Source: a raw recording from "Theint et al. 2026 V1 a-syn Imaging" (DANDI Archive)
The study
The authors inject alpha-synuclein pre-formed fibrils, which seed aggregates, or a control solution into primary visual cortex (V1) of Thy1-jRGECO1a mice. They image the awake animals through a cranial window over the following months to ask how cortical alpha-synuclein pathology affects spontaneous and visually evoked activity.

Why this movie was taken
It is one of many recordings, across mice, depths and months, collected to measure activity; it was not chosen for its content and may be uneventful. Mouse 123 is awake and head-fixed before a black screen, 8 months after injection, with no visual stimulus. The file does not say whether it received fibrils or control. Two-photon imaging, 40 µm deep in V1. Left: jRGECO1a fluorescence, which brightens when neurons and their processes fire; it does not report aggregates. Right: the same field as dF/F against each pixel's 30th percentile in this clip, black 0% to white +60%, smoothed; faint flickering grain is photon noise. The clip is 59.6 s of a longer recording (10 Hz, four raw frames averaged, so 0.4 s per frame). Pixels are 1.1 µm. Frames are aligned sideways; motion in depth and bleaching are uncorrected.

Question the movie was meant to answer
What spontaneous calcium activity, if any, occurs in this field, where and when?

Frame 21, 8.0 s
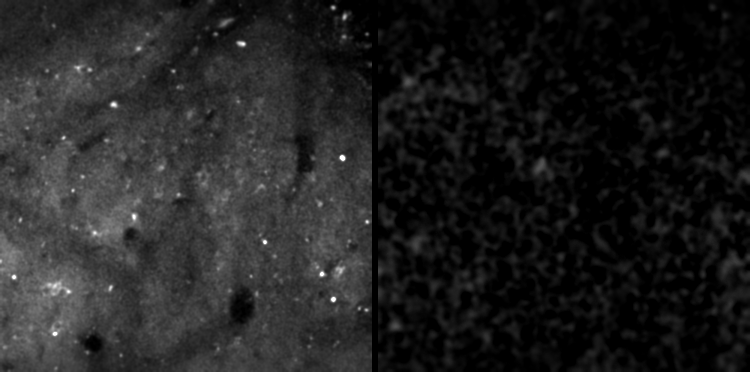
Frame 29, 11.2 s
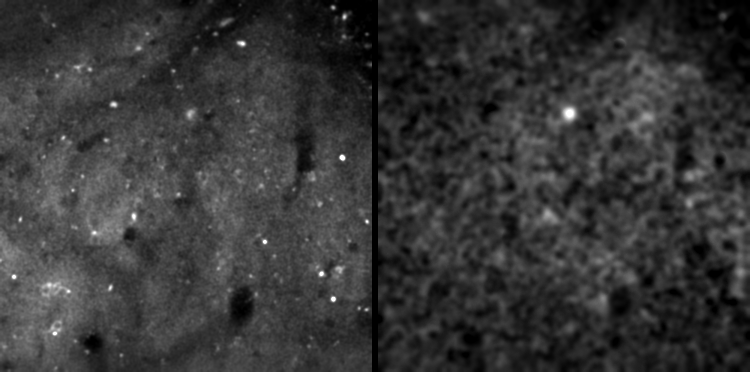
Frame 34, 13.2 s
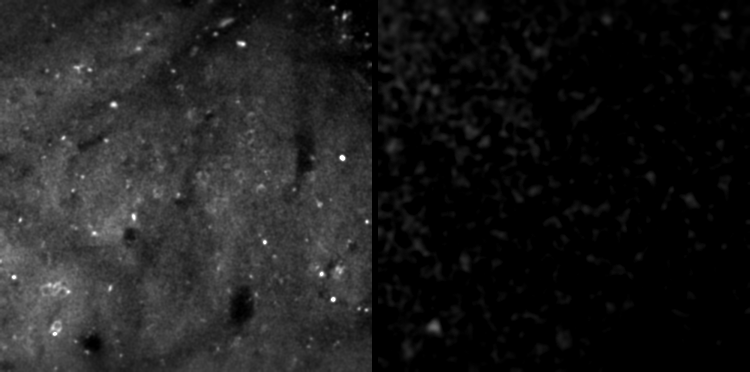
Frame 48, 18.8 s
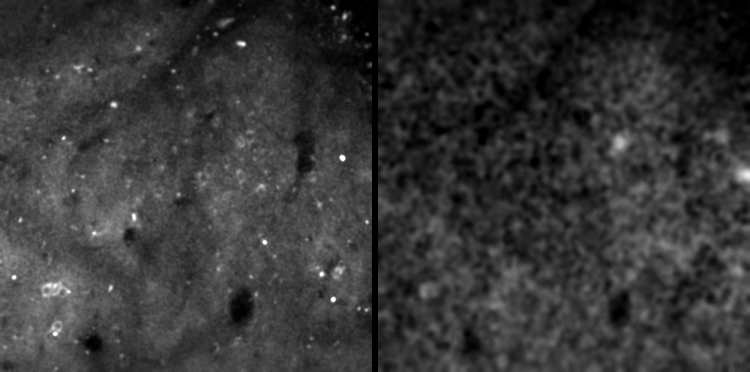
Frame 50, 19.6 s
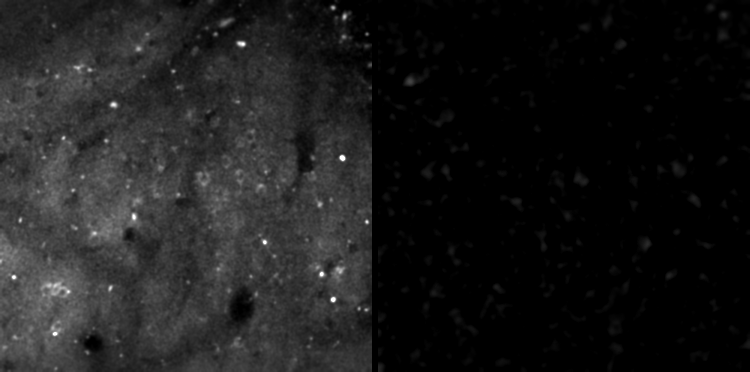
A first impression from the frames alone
The upper-left territory is separable from the rest in both directions: it activates alone, leads, lags or drops out early. Seen: this territory brightens with little change elsewhere at 4.4-5.2 s and again, strongly, at 55.2-55.6 s (25-29% against 7-11% centrally). The opposite also occurs. At 18.4 s and 27.2 s it stays at reference while the rest rises, then joins one frame later at 18.8 and 27.6 s. At 33.2 s it leads, and at 36.4 s it empties first. The notes stress the two solo events, but leading and lagging across the same border suggest two neuropil compartments with a variable delay, or waves that cross the field in different directions. Inference: a retinotopic or area border, a separate axon arbor domain, or one side of a tilted plane lying in a different sublayer. The border coincides with a probable surface vessel, so optics could sharpen it.

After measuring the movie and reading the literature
One corner of a resting cortex partly separate
In one of six one-minute recordings of mouse visual cortex, a corner of tissue beyond a dark band was clearly less synchronised with the rest than distance alone predicts and twice lit up mostly by itself, but the claim that it variably leads or lags the rest did not hold up.

What fails first. The reader's leads, lags and early dropouts are not distinguishable from ordinary scatter: 0 of 4 episodes reaches 2.1 robust SD of the corner's residual, and no back-to-back reversal was found. The correlation peaks at zero lag. A lag step of 0.033 s at the band ranks high among lines, but halves to 0.017 s when the solo events are left out, and lies below both the 0.4 s frame and the 0.1 s raster time. Waves in several directions are therefore not supported.

What stands is spatial. Upper-left neuropil, with cells and puncta masked, rose to 14.9% against 2.7% in the centre at frame 12, and to 22.1% against 8.0% at frame 139. Event 1 is even over the corner and about half as strong beyond the band at the same distance from the firing soma; event 2 leaks past it. Such solo frames are uncommon rather than unique: 2 of 20 corners in the other movies show one each.

The corner is separable without those events. At matched distance, correlation across the band is about 0.1 lower than within either side. The step is -0.108, and -0.083 with solo events removed, both intervals excluding zero, and it holds in both halves. Searches over hundreds of lines place it at the band. None of the 5 other movies has one as large.

The cause is untested. I first thought a vessel sharpened an ordinary falloff. I then measured dark bands in three other movies: two mice's bands carry almost no step, and one carries -0.039 and -0.022. So a band alone is not sufficient. A local structural discontinuity (vessel-separated processes or a tilt into another sublayer) remains my first choice at 0.45, with a functional border at 0.3. Focus change is unlikely, since masked structure in the corner is normal, but few inert puncta lie there and puncta elsewhere vary a little in the same frames.

Averaging could create apparent leads but not a spatial step; the plane's tilt could create the step; a one-minute excerpt could mislead about how often the corner acts alone.

The nearest opened paper, PMC5519560, reports coherent V1 neuropil with gentle decay and, in the passages read, no border. What is left as new is one step in one field. The source paper could not be opened, and treatment is unknown, so nothing here concerns alpha-synuclein.

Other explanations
(1) Functional border (retinotopic, V1/higher area or layer 1 module), about 0.3. For: step at all distances and in both halves of the clip; vessel bands alone usually do not produce it. Against: no independent marker; record labels only V1. Needs retinotopy; cannot be run.
(2) Local cell assembly or dendritic arbors only, about 0.12. For: the same cells fire in both events. Against: step survives removal of the events; event 1 is flat rather than radial.
(3) Motion in depth, about 0.05. Structural correlation of UL falls by -5 to -9 robust z in 5 frames with firing cells included, but stays within |z| 1.9 once masked; shifts match the rest of the field. Only 4 inert UL puncta were available. Outside the corner, frames 139-140 show a puncta-contrast z of -1.4 and -2.0 and frame 12 +2.8, so small depth motion is not excluded.
(4) Hemodynamic occlusion, about 0.05 (PMC12119086). No activity-independent channel, so not excluded.
(5) Waves in different directions or variable delay: about 0.03, not supported. Tile lags form one right-to-left gradient of about 0.13 s, close to the 0.1 s raster time; scan axis could not be identified.

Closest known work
Nearest opened: PMC5519560 (selected passages). Same: mouse V1 neuropil strongly correlated, decaying gently (about 11% by 200 µm). Different: gratings, layer 2/3, 200-250 µm windows, and no border in the passages read. Left as new: one line across which correlation drops by about 0.08-0.11 beyond distance, in a single field. PMC12119086 (selected passages): vessel occlusion distorts two-photon signals; a caveat. PMC11888233 (not opened; search text): layer 1 M2 modules in V1, a possible basis for domains. PMC13012721 (not opened): correlated variability across visual areas.

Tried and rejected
As causes of the step: shared photon noise (split halves), solo and lead/lag frames (removed), arbitrary line choice (line searches). As causes of the solo events: single-soma halo, sideways shift. Rejected as a general rule: dark band implies step. Rejected: variable lead/lag. Could not be run: 10 Hz lags, whole 3000-frame recording, retinotopy, z-stack, activity-independent channel, source-paper text. EXCERPTING: 600 of 3000 raw frames; a 59.6 s excerpt could over- or under-represent a border or solo events. AVERAGING: four raw frames hide lags below 0.4 s and can make a partial-frame onset look like a lead or lag; it cannot by itself make a spatial step. PROJECTION: none, single plane; but a tilted plane could place the two sides in different sublayers and produce the step. 8-bit display and smoothing of 1 px are too fine to produce it.

